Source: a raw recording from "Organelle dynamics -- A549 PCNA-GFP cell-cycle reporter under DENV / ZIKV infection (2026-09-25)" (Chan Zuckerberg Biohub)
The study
Live A549 human lung adenocarcinoma cells, endogenously tagged with PCNA-GFP, were left uninfected or infected with dengue or Zika virus (MOI 5; 70,000 cells seeded per well) and imaged in 3D on the mantis correlative label-free and light-sheet microscope.

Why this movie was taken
It is one of 33 fields filmed in the Zika well, part of a collection comparing uninfected (C2), dengue (C3) and Zika (C4) wells. It was not chosen for what it shows and may be uneventful. Left: PCNA fluorescence (white), a reporter of S-phase DNA replication foci, as the archive's projection, which may not span the full cell depth; gamma 0.55, bright parts can saturate. Right: label-free phase of the same field, one plane. Scale 0.227 µm per pixel. 91 frames, 30 min apart, 3 to 48 h after infection; virus was added before filming began. No channel reports which cells are infected. Bleaching, drift and focus are uncorrected. Contrast is fixed across the listed movies. Fields of one well can overlap, so they are not independent replicates.

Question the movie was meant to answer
In a Zika-exposed well, how do the PCNA signal, cell-cycle behaviour and cell appearance change, if at all, between 3 and 48 h?

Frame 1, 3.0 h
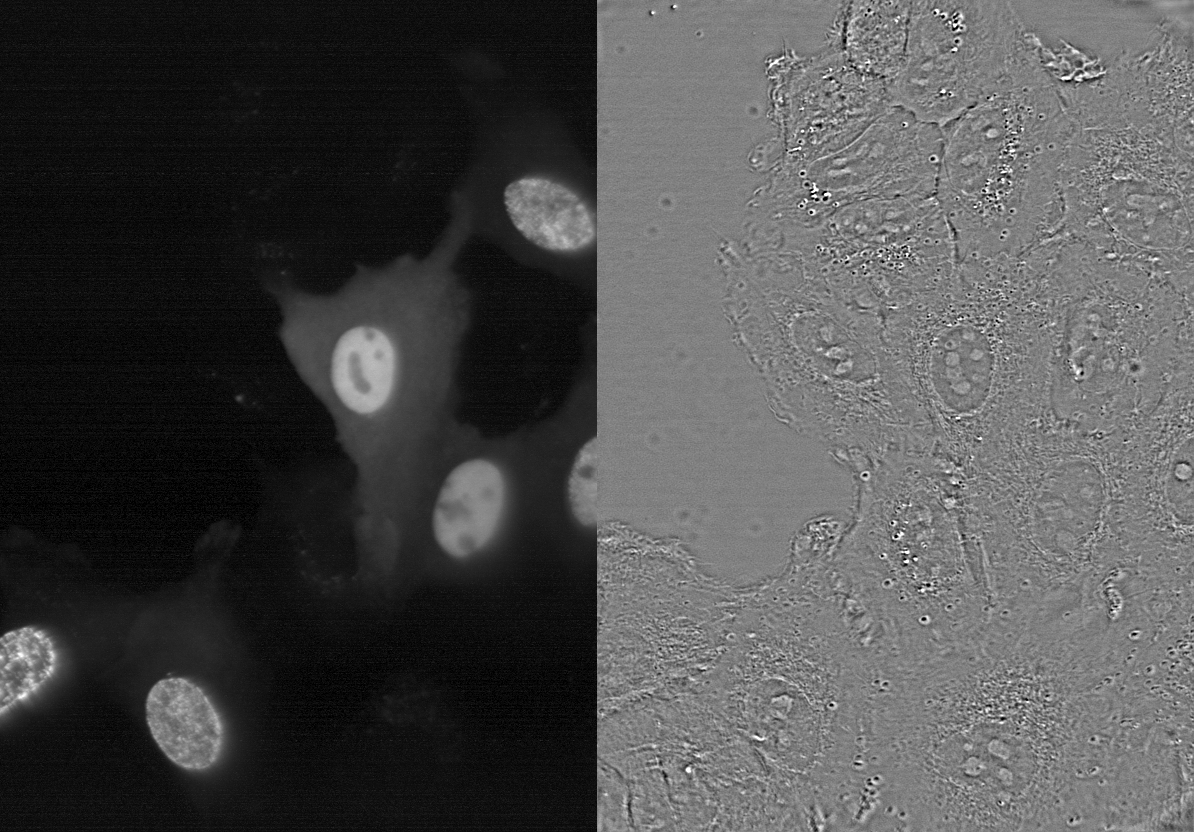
These A549 lung epithelial cells form a flat sheet bordering a bare patch, and the endogenous PCNA-GFP shows where some of them are in the cell cycle. PCNA is the sliding clamp that holds DNA polymerases on the template. It is diffuse in the nucleoplasm in G1 and G2 and gathers at replication sites in S phase, typically as fine foci early and fewer, coarser ones late.

Zika virus replicates on ER membranes in the cytoplasm, so any effect on PCNA would be indirect, through cell-cycle arrest, stress or death. At 3 h, entry and early translation are probably under way, but nothing here identifies infected cells.

The cells look healthy and cycling is unsynchronised. Two nuclei, near the upper and lower ends of the sheet, carry fine foci consistent with early to mid S phase, and one at the lower edge has coarser, brighter foci, suggesting later S. Two central nuclei have smooth PCNA excluded from nucleoli, so they are outside S phase; G1 and G2 cannot be separated from one frame. One of these also has marked cytoplasmic PCNA, probably from higher expression. Many cells with clear nuclei and nucleoli in phase show almost no PCNA, probably because they are untagged or express little, so the reporter covers only part of this population. Several of these cells hold dense perinuclear granules, perhaps lipid droplets or lysosome-related bodies, already present this early.

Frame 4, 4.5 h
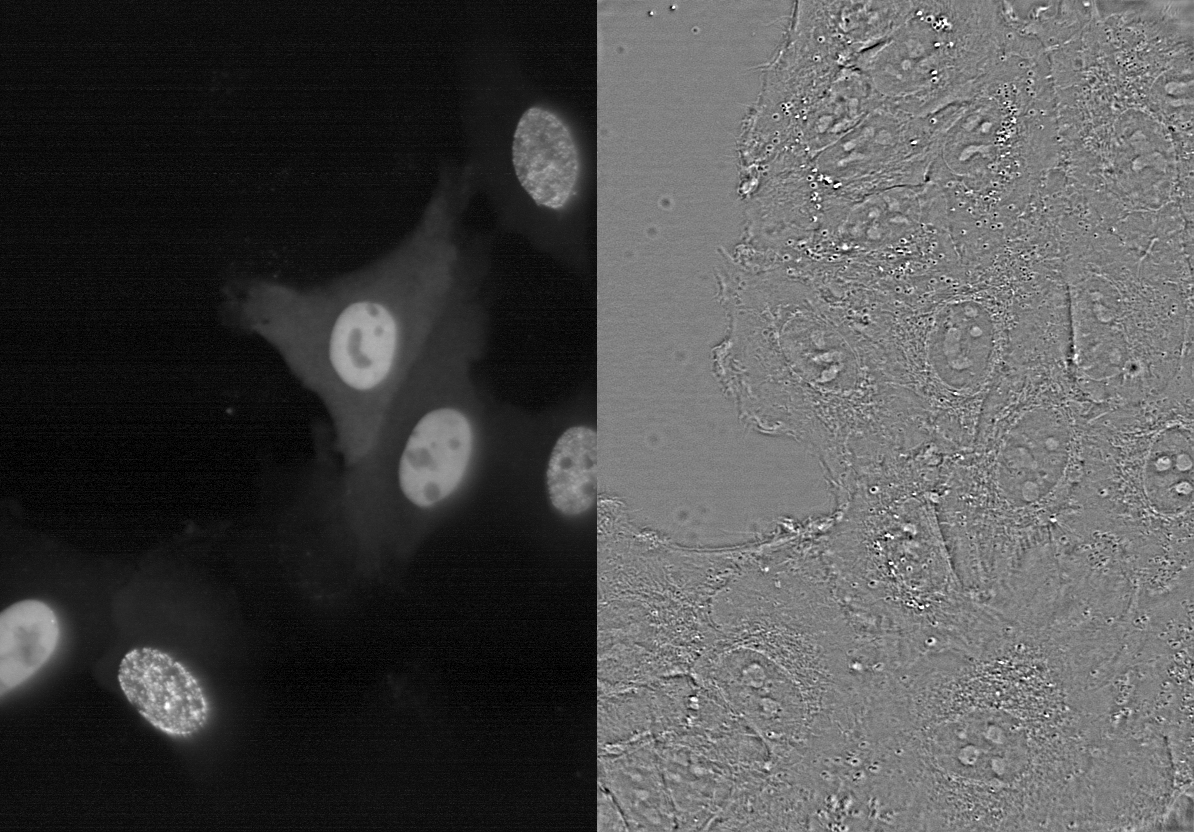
Replication is still progressing in these Zika-exposed cells, and one has finished S phase. The lower-edge cell's coarse PCNA foci became brighter and more distinct at 3.5 h, then nearly all dispersed by 4.0 h, leaving a smooth nucleus with dark nucleoli at 4.5 h. This order fits late-replicating heterochromatin being finished and clamps being unloaded, probably by the ATAD5 complex, as the cell enters G2. The loss took no more than about half an hour, and the nucleoplasm stays bright, so PCNA has redistributed rather than disappeared.

Its neighbour follows behind: fine foci have become fewer and coarser, consistent with mid to late S. The uppermost labelled nucleus and the one coming into view beside the central pair keep fine foci, while the central pair stays smooth, outside S phase.

The highly expressing central cell pushes a protrusion toward the bare patch and narrows at its rear, so it remains motile. Nothing here suggests a virus-induced replication block, though infection status is unknown.

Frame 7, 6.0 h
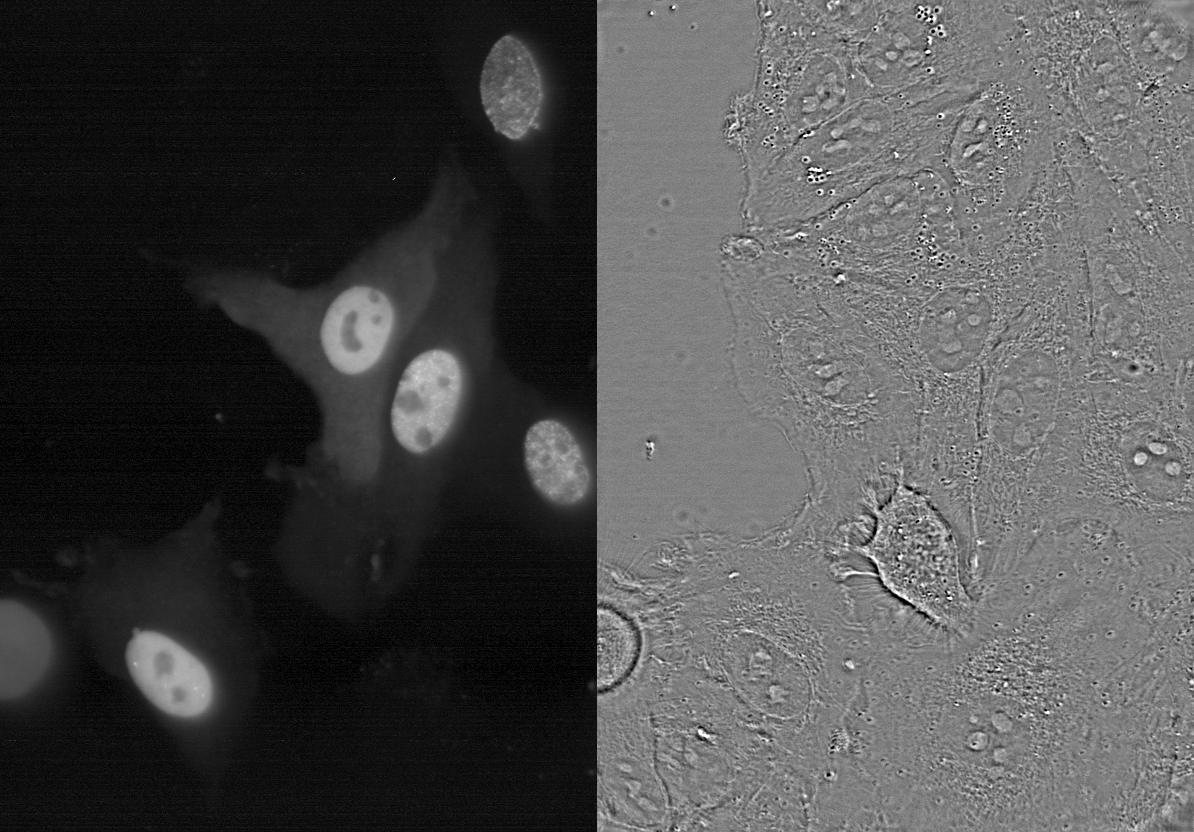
Three tagged cells now pass cell-cycle transitions, so this Zika-exposed population is still cycling. The lower-edge cell that finished S phase at about 4 h has entered mitosis: between 5.5 and 6.0 h it rounds up and its PCNA becomes dimmer and spread through the round cell, as expected once the nuclear envelope breaks down. That puts its G2 at about 2 h. Its neighbour follows: coarse foci peak at 5.0 h, only a few remain at 5.5 h, and the nucleus is nearly smooth by 6.0 h, marking late S into G2.

The lower cell of the central pair gains many fine foci only at 6.0 h, as origins fire in early S phase, so its earlier smooth state was G1. Its partner stays smooth. The uppermost cell's foci now also line the nuclear edge, perhaps mid S.

An unlabelled granular cell beside the bare patch abruptly contracts, leaving retraction fibres. Its angular outline could mean early death, stress or the start of mitotic rounding, and one frame cannot decide.

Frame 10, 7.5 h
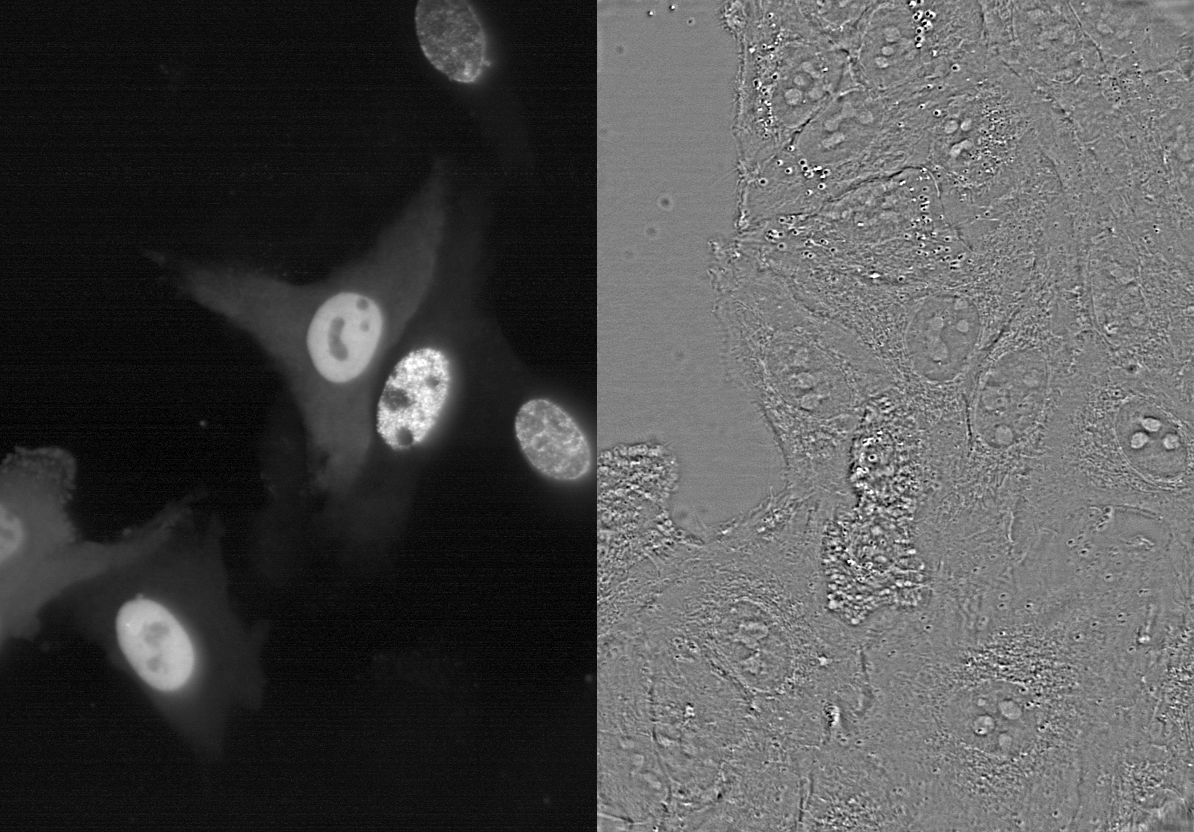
Two cells in this Zika-exposed well have now left mitosis. The contracted granular cell was probably rounding for division rather than dying: by 6.5 h it is two round, blebbing bodies, which flatten side by side by 7.5 h, as daughters do when they re-adhere. Their PCNA stays very faint, so the reporter could not have shown this division.

The tagged mitotic cell at the field edge also blebs and spreads by 6.5 h. A nucleus only slightly brighter than the cytoplasm is visible at 7.0 h, and by 7.5 h there is a ruffling lamella, so PCNA import into a re-formed G1 nucleus is probably still incomplete. Its sister is not identifiable, perhaps outside the field.

The lower central cell's foci brighten sharply by 6.5 h and persist, supporting S-phase entry with many clamps loaded; its partner stays smooth. The two upper and outer S-phase nuclei show more peripheral foci, consistent with mid S. The lower neighbour keeps only a few specks and remains in probable G2.

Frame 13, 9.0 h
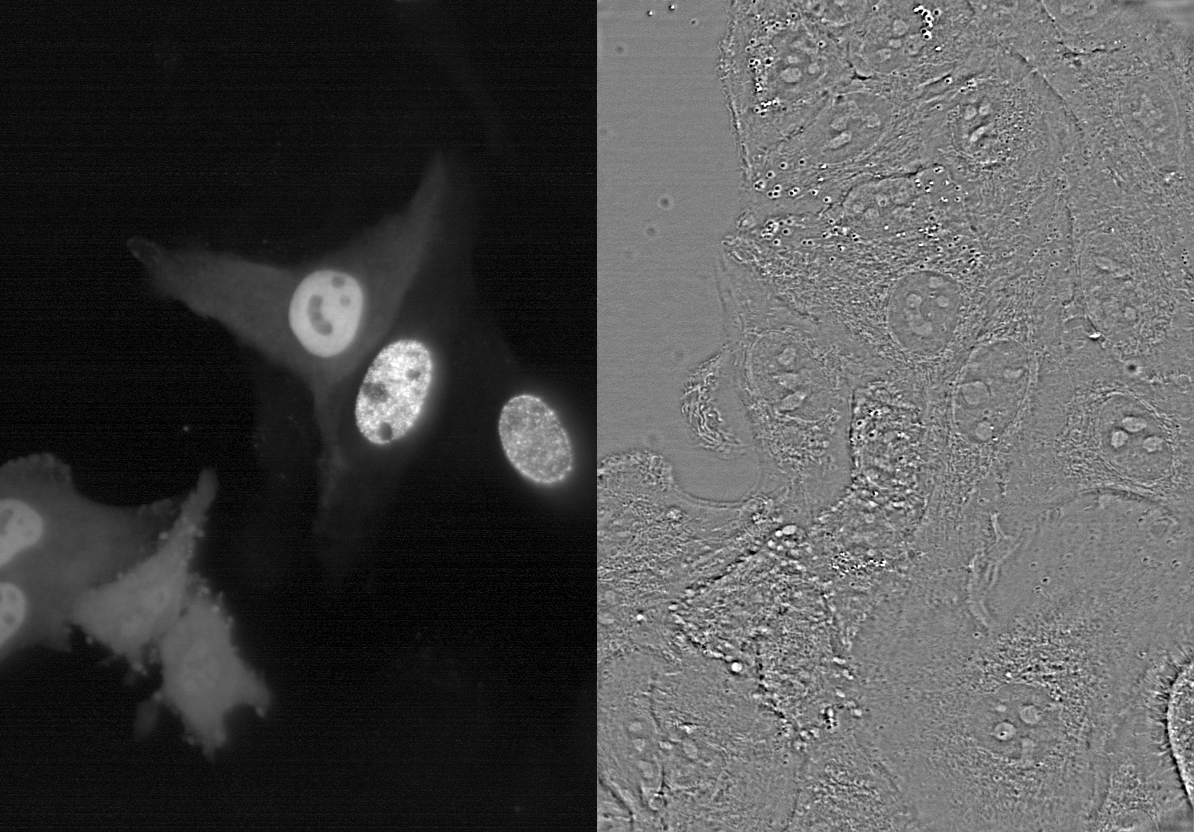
The second tagged cell near the lower edge has completed mitosis, following its neighbour on a similar schedule. At 7.5 h its PCNA was still nuclear. By 8.0 h it fills the whole, still angular cell, so the nuclear envelope has broken down before rounding is complete. The cell is a sphere at 8.5 h and two blebbing, spreading daughters at 9.0 h. Its G2 lasted about 2 h and its division roughly 0.5 to 1.5 h, giving no sign of a G2/M block, though its infection status is unknown.

The earlier division's missing sister has probably now entered the field: two smooth, nucleolus-bearing nuclei lie together at the edge, their brightness over cytoplasm showing PCNA import in early G1.

The upper central nucleus has stayed smooth for 6 h, far longer than those G2 phases, so G1 or arrest is likelier. Its lower partner keeps dense foci, still in S phase, as does the outer cell. An untagged cell rounds at the opposite field edge, perhaps for mitosis.

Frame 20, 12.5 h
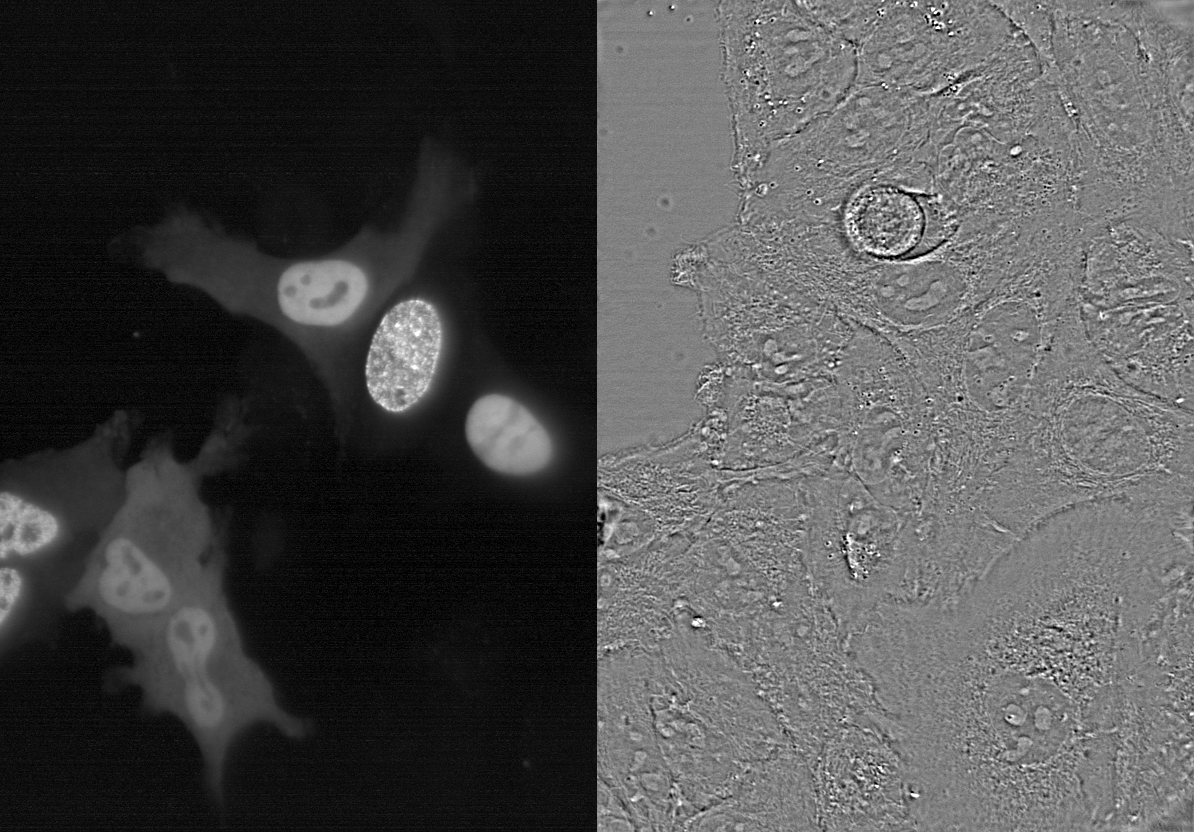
The population keeps replicating and dividing, with no sign of a general cell-cycle block by 12.5 h. The outer tagged cell finishes S phase: its fine PCNA foci coarsen by 10.0 h and become large and discrete at 11.0 h. Only a few remain at 11.5 h, and the nucleus is smooth by 12.0 h, so late replication ends and the cell enters G2. The lower central cell is slower, still filled with foci about 6.5 h after S-phase entry, while its upper partner stays smooth.

The second pair of daughters rebuilds nuclei, PCNA concentrating above cytoplasmic level from 9.5 h. Both nuclei are single, rounded bodies at 9.5 h, but one narrows at its waist by 10.0 to 10.5 h and is a dumbbell by 12.5 h. It was squeezed or pulled after it had reassembled, which fits a force from the cytoplasm or cytoskeleton better than a fault in reassembly. The older daughters at the edge gain bright foci around their nucleoli at 10.0 to 10.5 h, so they probably enter S phase about 4 h after birth, though they are cut off by the field.

Several untagged cells round up. One pair at the sheet's far edge is clearly dividing at 11.5 h, and a sphere above the central pair at 12.5 h is probably mitotic.

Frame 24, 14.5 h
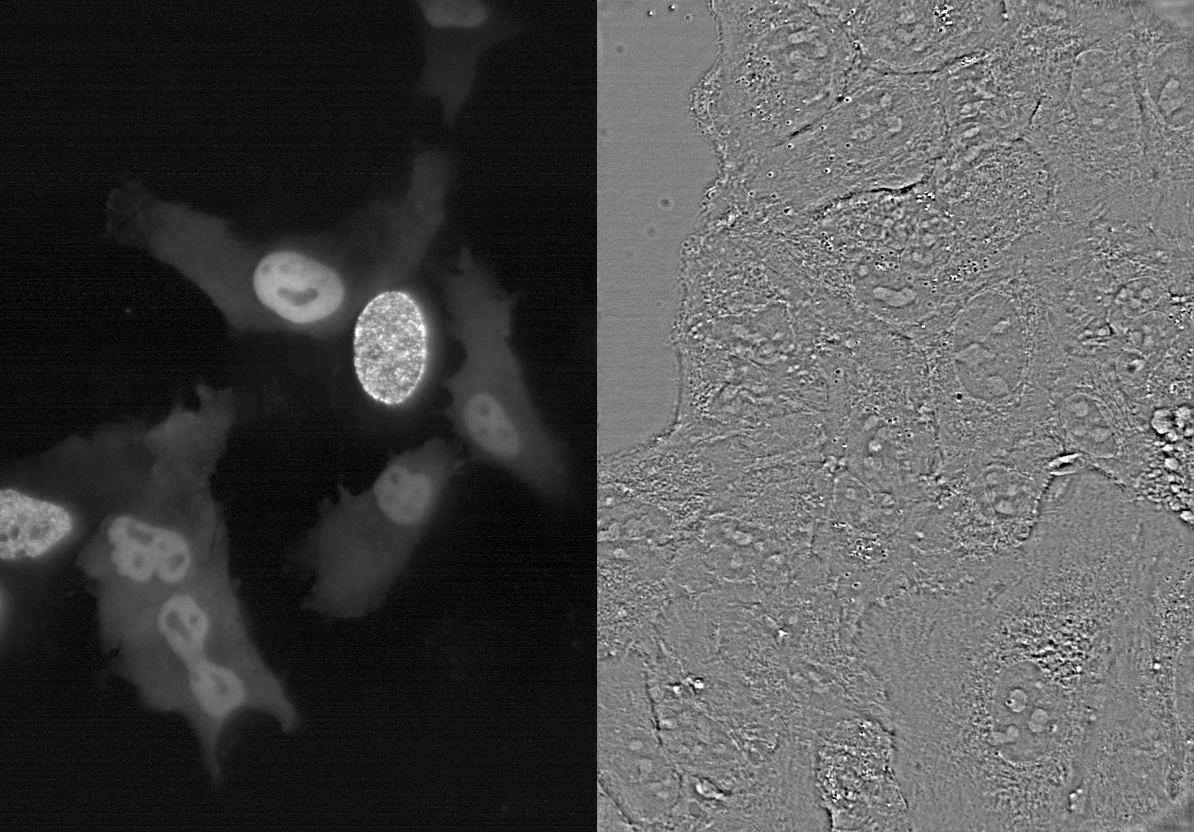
The outer tagged cell divides after a short G2, so this Zika-exposed population still passes G2/M. Between 12.5 and 13.0 h it rounds and its PCNA spreads through the whole cell as the envelope opens, about 1 h after its last foci cleared. Two blebbing daughters are apart by 13.5 h, and by 14.5 h both have spread, with PCNA reimported into small nuclei around dark nucleoli. The untagged sphere also proves mitotic, re-flattening as a pair by 13.0 to 13.5 h.

The lower central cell is still replicating after about 8.5 h, its foci now lining the nuclear edge, consistent with mid S; its partner stays smooth. The visible older edge daughter now has a speckled nucleus, strengthening the case for S-phase entry.

The later daughters' nuclei keep changing shape hours after mitosis. The dumbbell's waist is drawn out into a thin neck by 14.5 h and its sister becomes increasingly lobed. Continuing deformation in interphase points to pulling or pressing from the cytoplasm, although a chromatin bridge left by faulty segregation cannot be excluded, and nothing ties either to virus. A persistent cluster of bubble-like blebs at the far edge could be a dying cell.

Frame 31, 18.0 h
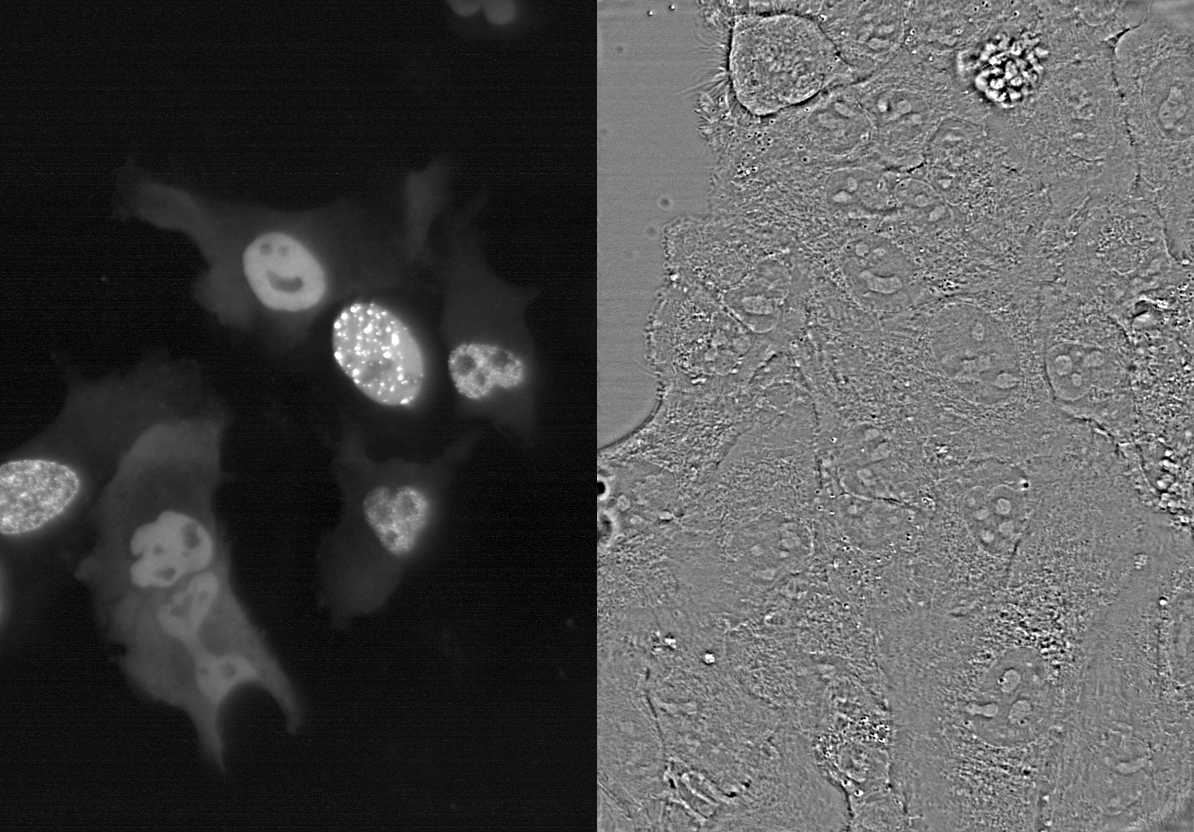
Replication is both ending and restarting in this Zika-exposed population. The lower central cell, in S phase since about 6 h, nears the end: its dense foci coarsen from 16.0 h into large clusters by 17.0 to 17.5 h, and by 18.0 h fewer remain against a brighter, smooth nucleoplasm as clamps unload. About 12 h of S phase is long but completing, so this is not an obvious replication block.

Both daughters of the 13 h division are smooth at 16.0 h and patterned with foci by 17.0 h, so they enter S phase nearly together after a G1 of only about 3 to 4 h. The edge cell keeps fine foci. The upper central cell, smooth for 15 h, and the lobed and dumbbell nuclei have not visibly started replicating; a long G1 or an arrest would look the same.

Untagged cells still divide: one rounds at 15.5 h with a central bar, probably aligned chromosomes, and has flattened by 16.0 h. Another abruptly breaks into clustered blebs at 17.5 h, suggesting apoptosis, though a viral cause is unproven. A third contracts beside the bare patch at 18.0 h, possibly for mitosis.

